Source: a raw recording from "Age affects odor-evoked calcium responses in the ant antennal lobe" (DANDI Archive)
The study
The authors image odour-evoked calcium signals in the antennal lobe of living clonal raider ants (Ooceraea biroi) and ask whether odour coding differs between young, nurse-like ants (about two weeks old) and older, forager-like ants (about two months old).

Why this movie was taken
It is one of many recordings across ages, five general odorants, two alarm pheromones and solvent. This is a 61-day-old worker given 48% ethanol in paraffin oil, triggered from 2.4 to 7.4 s. GCaMP6s in Orco-positive olfactory sensory neurons reports calcium in their axons in the glomeruli. Right antennal lobe; up is lateral, right is anterior, though the picture may be rotated or mirrored. Two-photon; top row: mean of 4 planes 25-70 µm deep; bottom: mean of 4 planes 85-130 µm deep. Left: fluorescence, contrast fixed per row. Right: dF/F against the first 3 volumes (dark grey none, brighter a rise, black a fall). 40 volumes, 1.21 s apart, 0 to 47.18 s; 0.385 µm per pixel. Only 8 of 33 planes are used, so some glomeruli are missed. Planes are aligned in x and y only; depth shifts can cause flicker or mottling, and bleaching slow dimming.

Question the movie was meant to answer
Does calcium in the imaged parts of the lobe change around the ethanol stimulus and, if so, where, when and for how long?

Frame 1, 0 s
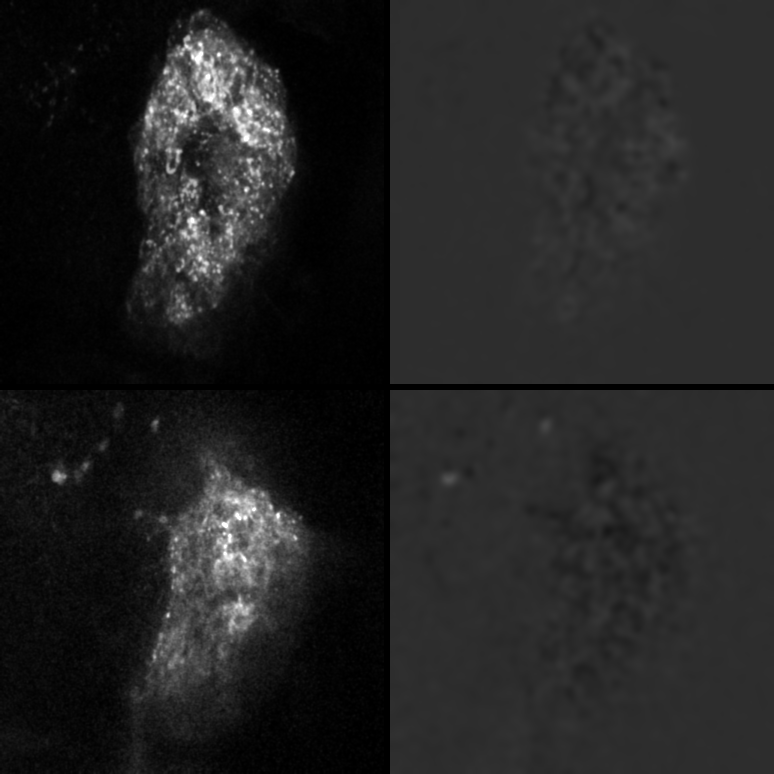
The antennal lobe is the ant's first olfactory relay, where axons of antennal sensory neurons end in glomeruli. In insects generally, an odour opens receptor-Orco cation channels in the antenna, spikes travel down the axons, and calcium enters the terminals through voltage-gated channels and drives transmitter release onto projection and local neurons. Neurons sharing a receptor usually converge on the same glomerulus, and clonal raider ants have about 500 of these, so an odour is read as the set of glomeruli that respond. Here GCaMP6s reports that presynaptic calcium, and the ethanol trigger at 2.4 s will test which glomeruli, if any, respond in this older worker.

The sensory axons are now unstimulated. Their terminals fill the lobe with punctate resting fluorescence, probably packed varicosities, around a poorly labelled centre in the shallow slab that may hold neurites of Orco-negative neurons. Calcium sits near baseline: dF/F shows only fine mottling, slightly raised in the shallow slab and slightly lowered in the deep one, with no glomerulus-sized patch standing out. Because this volume belongs to the baseline, such small offsets probably reflect noise or slight depth shifts. A few bright bodies beyond the deep lobe, of uncertain identity, show small rises, so fluctuation there cannot be taken as an odour response.

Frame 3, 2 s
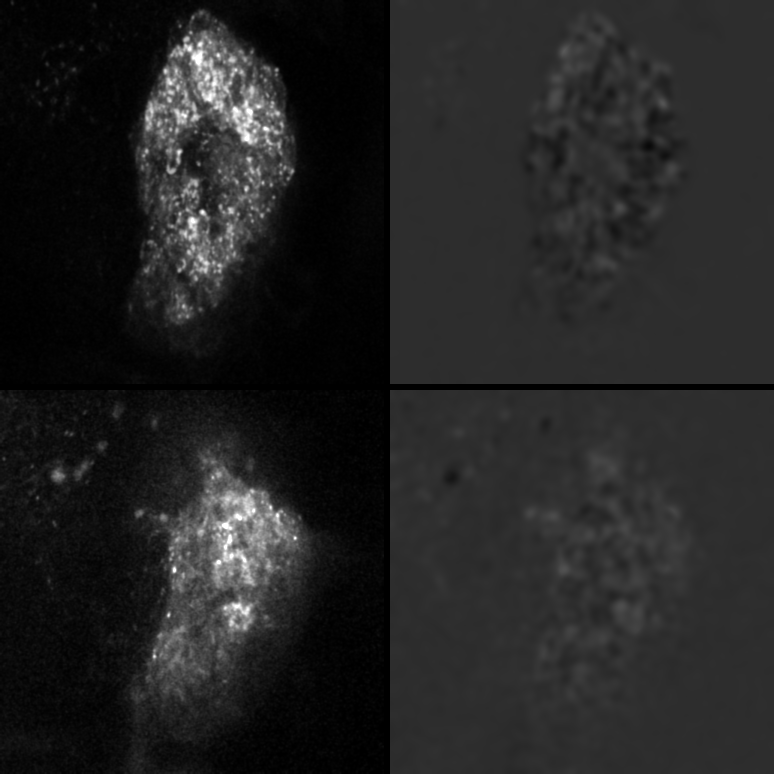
The sensory axons show no clear odour response yet, which is expected: this volume begins about when the trigger opens, and ethanol vapour must still reach the antenna, open its channels and drive spikes before GCaMP6s can report calcium in the terminals.

The overall layout of resting fluorescence holds, but between 1 and 2 s both slabs change abruptly. The shallow terminals now show a balanced mixture of small rises and falls, while the deep slab is raised by about 4% overall. A change shared by the whole lobe fits a small shift in depth better than activity in particular axons.

One cluster in the deep lobe, about the size of a glomerulus, dips at 1 s and is then slightly raised and sharper. Its axons may be spontaneously active, but the same depth shift is at least as likely, since neighbouring deep terminals and the beaded structures beside the lobe brighten faintly too. The bright bodies beyond the lobe have swung from a rise to a fall, supporting the earlier caution about them. Because this volume is also part of the baseline, only a rise that persists in that cluster would count as a response.

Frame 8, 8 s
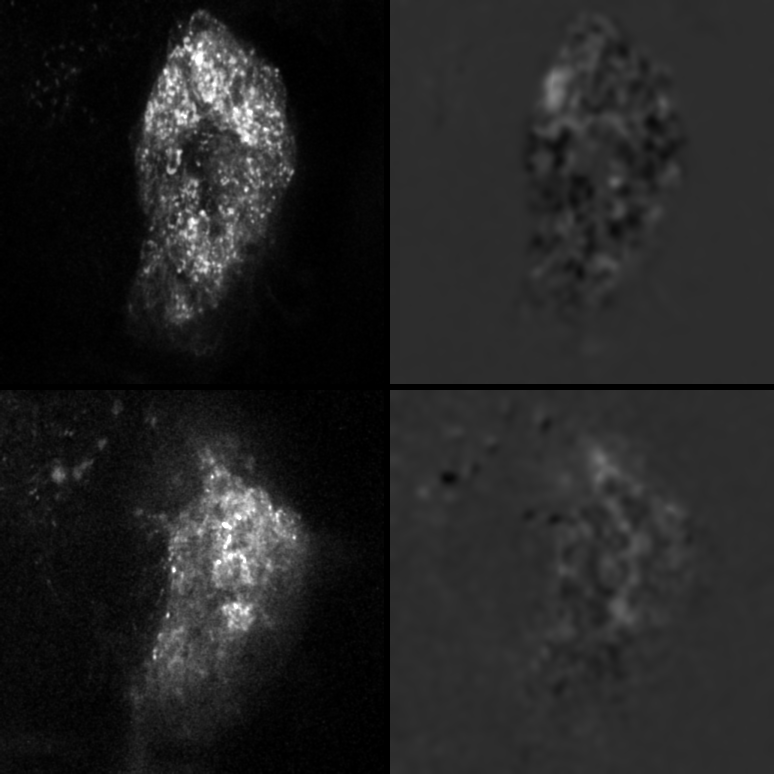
A small group of Orco-positive axons now appears to be responding to ethanol. Near the lateral-posterior margin of the shallow slab, one compact patch of about 200 square micrometres stands clear of the mottling by 5 s, about 2 to 3 s after the trigger. It climbs to roughly 20 to 30% above baseline at 7 s, as the trigger closes, and holds near that level at 8 s. The labelled varicosities and the spaces between them brighten together while their pattern stays the same, as a calcium rise would produce and a focus shift usually would not. Ethanol probably activates neurons sharing one or a few receptors, so calcium enters their terminals in one glomerulus or a few neighbours. Vapour delivery and slow GCaMP6s kinetics could explain the lag.

Most other shallow terminals show patchy rises and falls in similar numbers, more likely depth shift than excitation or inhibition. The deep slab stays faintly raised overall. The deep cluster flagged earlier falls back at 4 s and again at 7 s, then jumps up at 8 s; such erratic changes do not make a clear response. The deep lateral tip brightens, fades and brightens again while bodies outside the lobe darken, suggesting movement in depth.

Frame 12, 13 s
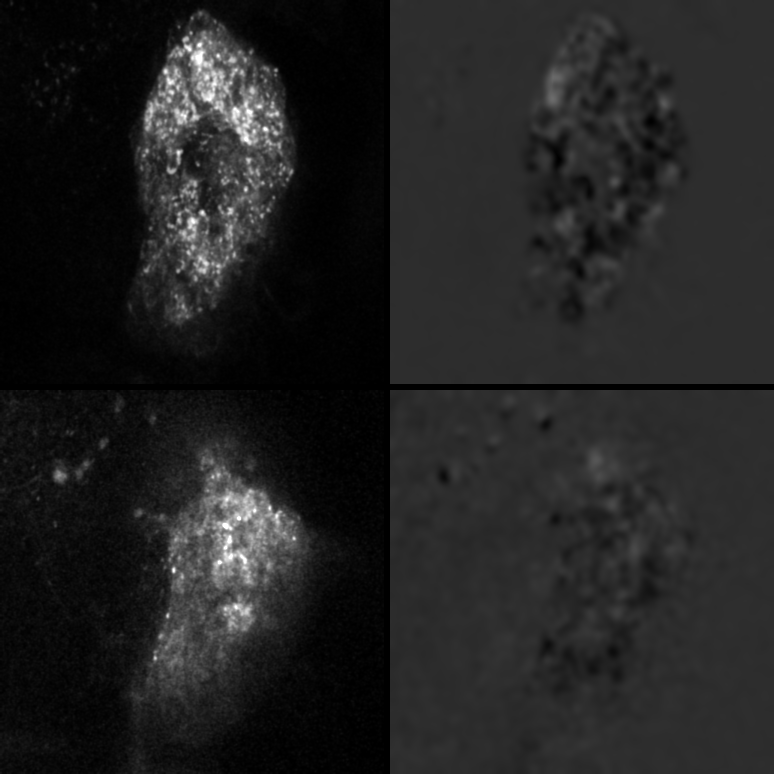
The responding sensory axons are slowly returning toward rest: the lateral-posterior shallow patch holds near its peak until about 10 s, then weakens by 11 to 13 s, still clearly above baseline more than 5 s after the trigger closed. In other neurons GCaMP6s usually decays within a few seconds, so indicator kinetics alone probably cannot explain so long a tail. Residual ethanol at the antenna, continued firing or slow calcium clearance from the terminals could contribute. In fruit flies too, calcium signals in sensory axons can outlast the odour (PMC5960692).

The deep lateral tip stays raised throughout, strongest near 10 s, then fades even as most of the deep lobe slips slightly below baseline. It could be a second response site in a neighbouring glomerulus, but its earlier on-and-off brightening and its place at the lobe's rim leave focal movement at least as likely. The previously flagged deep cluster is raised at 8 and 10 s but near baseline by 11 s. That drop within one volume is faster than the patch's decline and too abrupt to call a response. Patchy falls elsewhere still do not show inhibition, since drift and bleaching could produce them.

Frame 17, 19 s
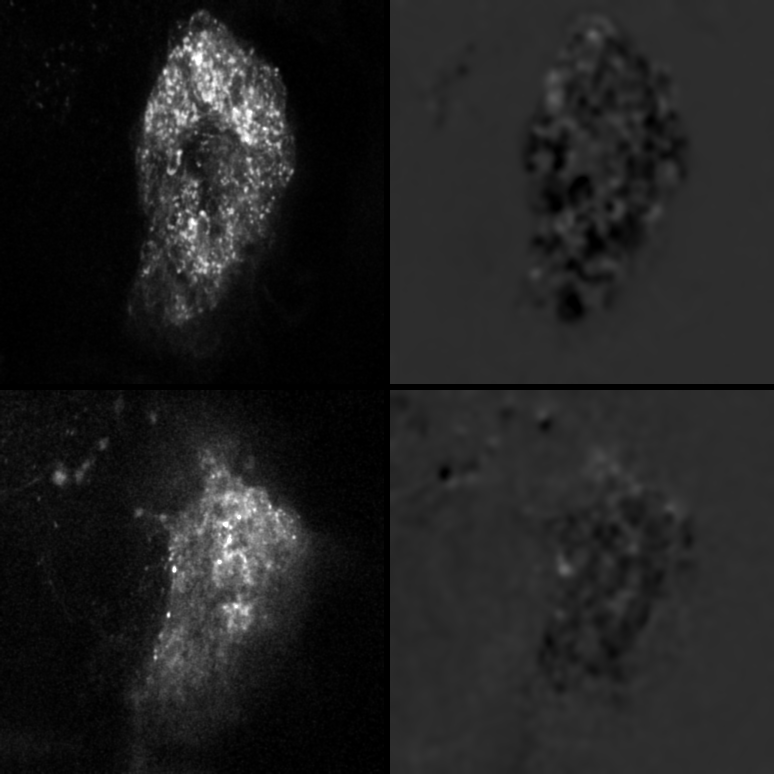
The ethanol-responsive sensory axons are close to rest by 19 s: the lateral-posterior shallow patch holds a modest rise until about 17 s, then drops to a faint remnant, nearly 12 s after the trigger closed. Part of that last drop at 18 s is shared by the rest of the lobe, which dims in the same volume, so a small shift in depth probably makes the calcium fall look steeper than it is. Calcium entry into these terminals has probably almost stopped as residual odour clears and pumps and exchangers remove what remains.

The deep lateral tip also fades, but not smoothly: it brightens again at 15 s before declining. This weakens its case as a second response site, because the lobe's anterior shoulder brightens at the same time, as a depth shift would cause. The previously flagged deep cluster flickers up at 15 and 17 s only, so it still shows no sustained response.

A small spot on the deep posterior margin rises at 19 s, as it briefly did at 10 s, probably one bright varicosity shifting or firing spontaneously. Shallow falls deepen toward the medial end while puncta outside the lobe also dim, favouring drift or bleaching over inhibition.

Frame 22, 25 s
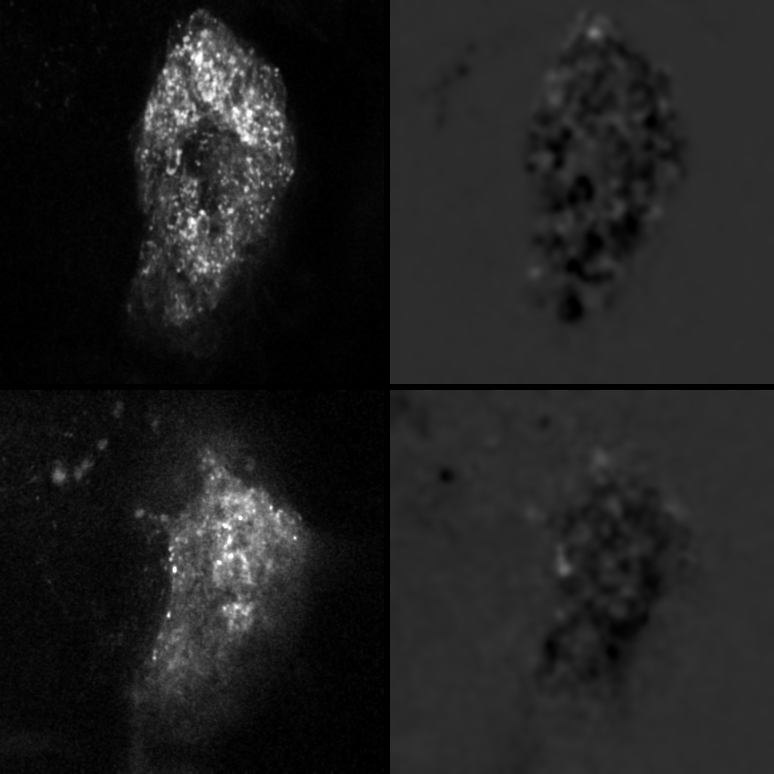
The ethanol-responsive sensory axons have returned close to rest. The remnant in the lateral-posterior shallow patch is still faintly visible at 21 s, then sinks into the mottling by 25 s, nearly 18 s after the trigger closed, and no new glomerulus-sized response replaces it. Most calcium in these terminals has probably been cleared, so their drive onto projection and local neurons should be near resting levels. Because the shallow slab as a whole has dimmed by about 7%, a small residual rise in the patch could be hidden if bleaching is shared.

The deep lateral tip brightens briefly at 21 s and fades again, as it did near 10 and 15 s. Such recurrence long after the odour points to movement in depth or spontaneous firing, further weakening the case for a second response site.

The spot on the deep posterior margin is strongest at 21 s and persists through 25 s, which argues against a single spontaneous burst. Drift bringing a bright varicosity into the imaged planes fits better. From 22 to 25 s the sharpest new fall develops at the deep anterior-medial edge, in the cluster that flickered up earlier. Falls elsewhere in the deep lobe also deepen. Both suit drift or bleaching, though delayed suppression cannot be excluded.

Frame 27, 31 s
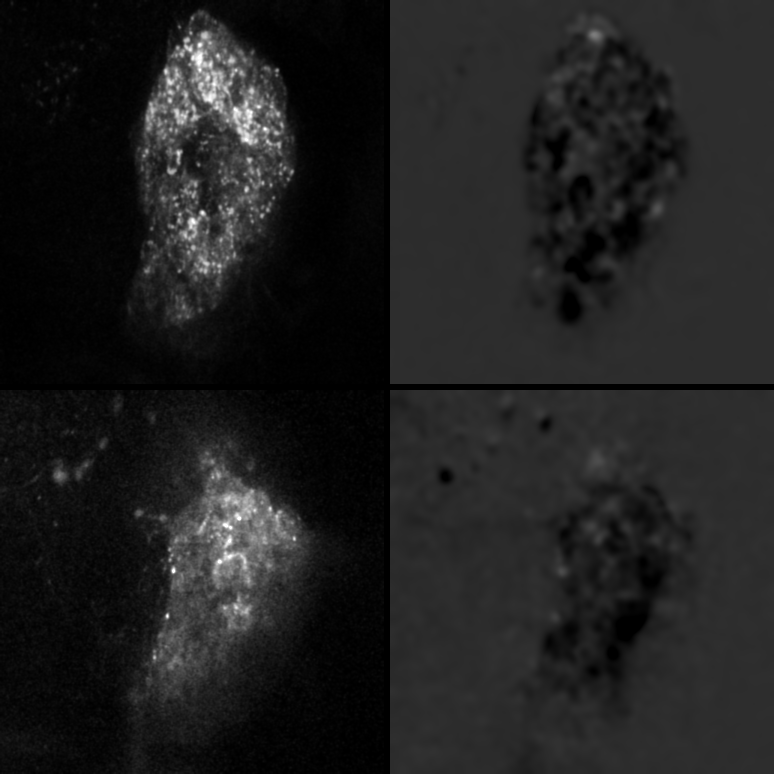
The Orco-positive sensory axons stay at rest from 25 to 31 s: no new glomerulus-sized response appears, and the lateral-posterior shallow patch shows no renewed response. Its terminals have probably not been re-excited, so the ethanol response looks like a single, slowly decaying episode with no delayed second phase.

The deep lateral tip and the deep posterior-margin spot dim at 27 s, brighten together at 29 to 30 s and fade by 31 s, with a weak rise just inside the lobe. This shared timing suits tissue moving in depth better than separate spontaneous firing. A small spot at the shallow lateral tip remains raised throughout, too steady to look like a burst of firing and perhaps also drift.

Falls persist across the deep lobe and strengthen along its anterior-medial edge by 27 s. Since two bodies outside the lobe also stay low, drift and bleaching remain likelier than suppression. Another deep cluster keeps the ring of labelled terminals it has had since the start, possibly a glomerular rim, without a calcium rise.

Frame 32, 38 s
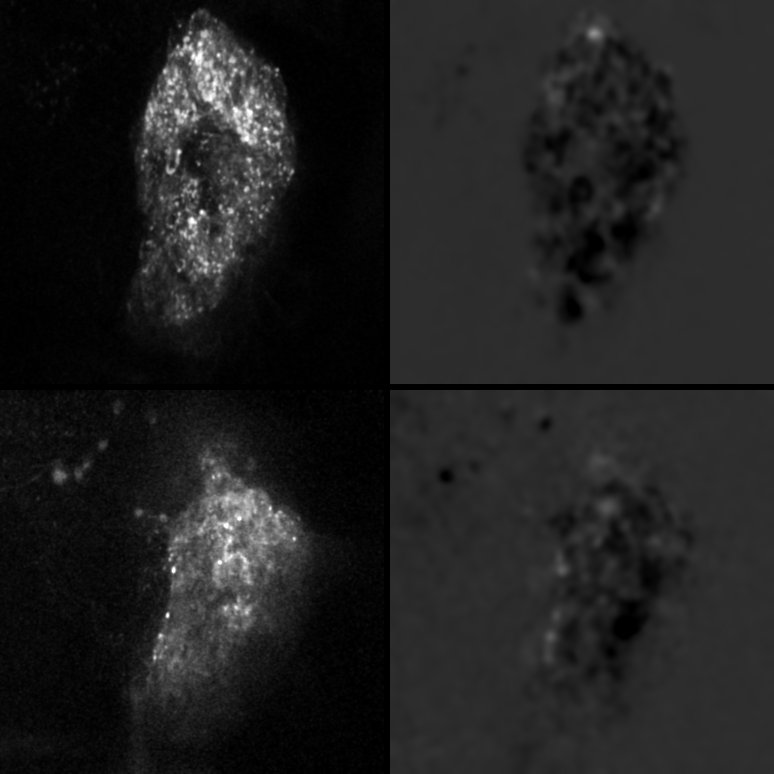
The Orco-positive sensory axons remain without a new odour response about 30 s after the trigger closed. The lateral-posterior shallow patch shows only faint brightness within the mottling, so nothing suggests that its terminals have been driven again.

The deep lateral tip brightens at 33 to 34 s, fades by 36 s and faintly returns, continuing its irregular flicker. The small area just inside the lobe now stays raised through 38 s even as the tip fades, so the shared timing I stressed earlier is not the whole story. Late firing is possible, but slow drift is likelier this long after the odour.

Labelled puncta along the deep posterior edge rise together from about 35 s while falls beside them ease, as expected if bright varicosities shift into focus. Some shallow falls also ease at 36 s, then partly return. Bleaching does not reverse, so movement or changing calcium must contribute, and movement is likelier because many terminals change together. A compact fall at the deep anterior-medial edge persists, and local suppression there remains possible but unproven.

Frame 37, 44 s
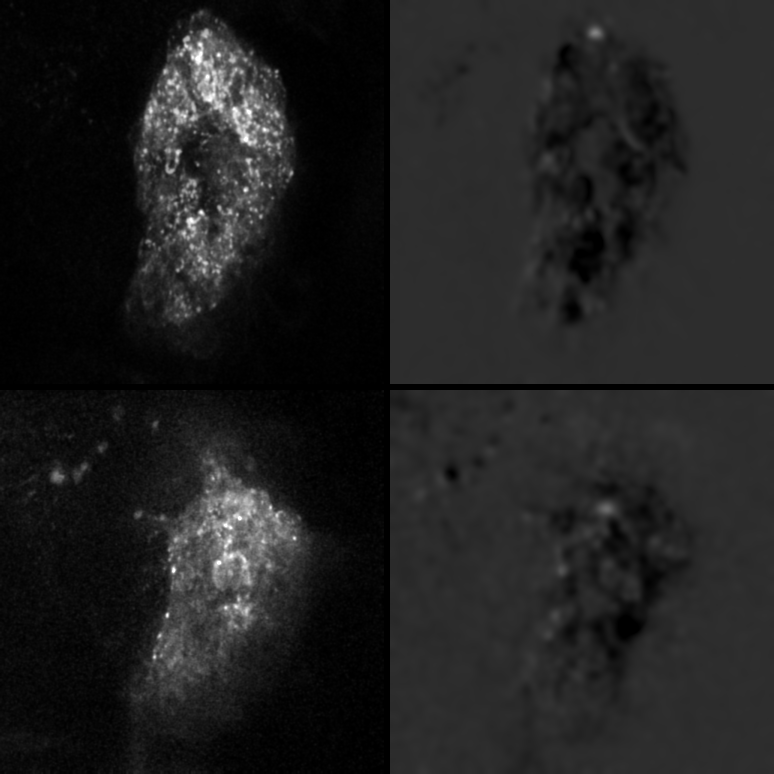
The Orco-positive sensory axons remain without a new odour response to 44 s, more than 36 s after the trigger closed. The lateral-posterior shallow patch stays within the mottling, so its terminals show no sign of renewed calcium entry.

The deep lateral tip drops to near baseline from 39 s, while the small area just inside the lobe stays raised and sharpens by 42 to 44 s. The two have now separated, so they are probably different structures. Lasting local activity is possible in the inner one, but its late, gradual appearance fits a bright cluster drifting into focus better than ethanol-driven firing.

The deep posterior puncta lose about half of their rise, and a thin raised line now borders a fall in the shallow anterior lobe, as a displaced edge would produce. The deep ring of terminals keeps its contrast with its dimmer centre and shows no strong calcium rise. The compact anterior-medial fall persists; that steadiness suits labelled tissue leaving focus, though suppression cannot be excluded.

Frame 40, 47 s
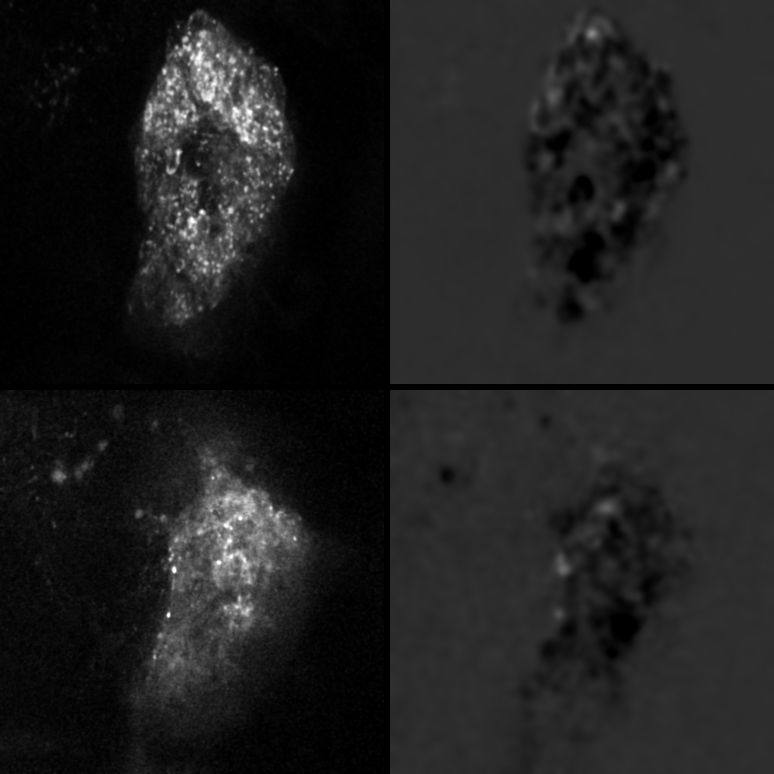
The Orco-positive sensory axons finish the recording without a convincing second response, almost 40 s after the trigger closed. In the last volume, faint rises appear along the lateral-posterior edge of the shallow slab, but mottling strengthens across the whole slab at once and puncta beyond the lobe come into view. That points to tissue moving through focus rather than renewed calcium entry.

The deep posterior-margin spot sharpens from 45 to 47 s while puncta medial to it hold steady, and the deep lateral tip brightens only at 46 s. The area just inside the lobe stays raised, so local activity there remains possible. The anterior-medial fall broadens slightly by 46 s, but no more than it had varied before; drift could explain this, though suppression is not excluded.

Overall, ethanol probably activated few of the imaged sensory axons: one lateral-posterior shallow patch rose by 5 s, was strongest from about 7 to 10 s and was nearly gone by 21 to 25 s. Responses in unsampled planes could have been missed.

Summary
Orco-positive sensory neurons carry odour information from the antenna to glomeruli, where calcium entering their axon terminals drives transmitter release. GCaMP6s reports that presynaptic calcium. Through the trigger's onset at 2.4 s, the terminals showed only mottling, with one abrupt lobe-wide change between 1 and 2 s that was probably a small depth shift. By 5 s, one compact patch of about 200 square micrometres near the lateral-posterior margin of the shallow slab had risen, probably as ethanol excited neurons sharing one or a few receptors. Calcium there peaked at 7 s, as the trigger closed, held to about 10 s, was still modestly raised at 17 s and was nearly back in the mottling by 21 to 25 s. Lingering vapour, continued firing or slow calcium clearance could explain this tail.

The patch did not clearly respond again. The deep lateral tip rose around 7 to 10 s but flickered before and long afterwards, often together with the lobe's anterior shoulder, so movement in depth is its likelier cause. Falls spread through both slabs while puncta outside the lobe also changed, so drift and bleaching probably explain much of the late pattern.

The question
The movie answers partly. Calcium probably changed around the ethanol stimulus in one small part of the imaged lobe: the shallow lateral-posterior patch. It is indistinct at 0 s, raised by 5 s, strongest from 7 to 10 s at roughly 20 to 30% above baseline, modest to 17 s and almost gone at 21 to 25 s. Its varicosities kept the same pattern as they brightened and dimmed, which favours calcium over a focus shift. The response therefore lasted about 15 to 20 s, outliving the 5 s trigger; shared dimming of the slab could hide a small further tail. Most other imaged terminals showed no convincing rise, and the deep lateral tip remains doubtful.

The effect was not clearly repeatable: in a second ethanol recording under the same subject id, the matching place rose by only about 3%, though depth may differ slightly. That recording's deep lateral tip also rose near the trigger and flickered later. One trial without a solvent control cannot prove ethanol specificity, and unsampled planes could hide responses.

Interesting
1. One deep cluster was raised at 2, 8 and 10 s, flickered to 17 s, then sits where the compact anterior-medial fall develops from 22 to 25 s and remains to 47 s. Brief excitation followed by reduced resting calcium is possible, but its jumps up and down between single volumes suit drift better; confidence is low. Repeated ethanol and paraffin-oil trials with full-stack registration and a calcium-independent marker would test this.

2. Several clusters bright at 0 s, including one at the shallow medial end, dimmed by 25 s and stayed low. Their axons may have begun with high spontaneous activity that declined, but drift and bleaching are at least as likely. Longer baselines and recordings after cutting the antennal nerve could separate these.

3. Some deep terminals form a ring around a dimmer centre throughout the recording. In honeybees, sensory terminals concentrate in the glomerular rim, so this may reflect similar layering. I am moderately confident of the ring, less of its identity; synaptic and projection-neuron labelling or electron microscopy would test it.

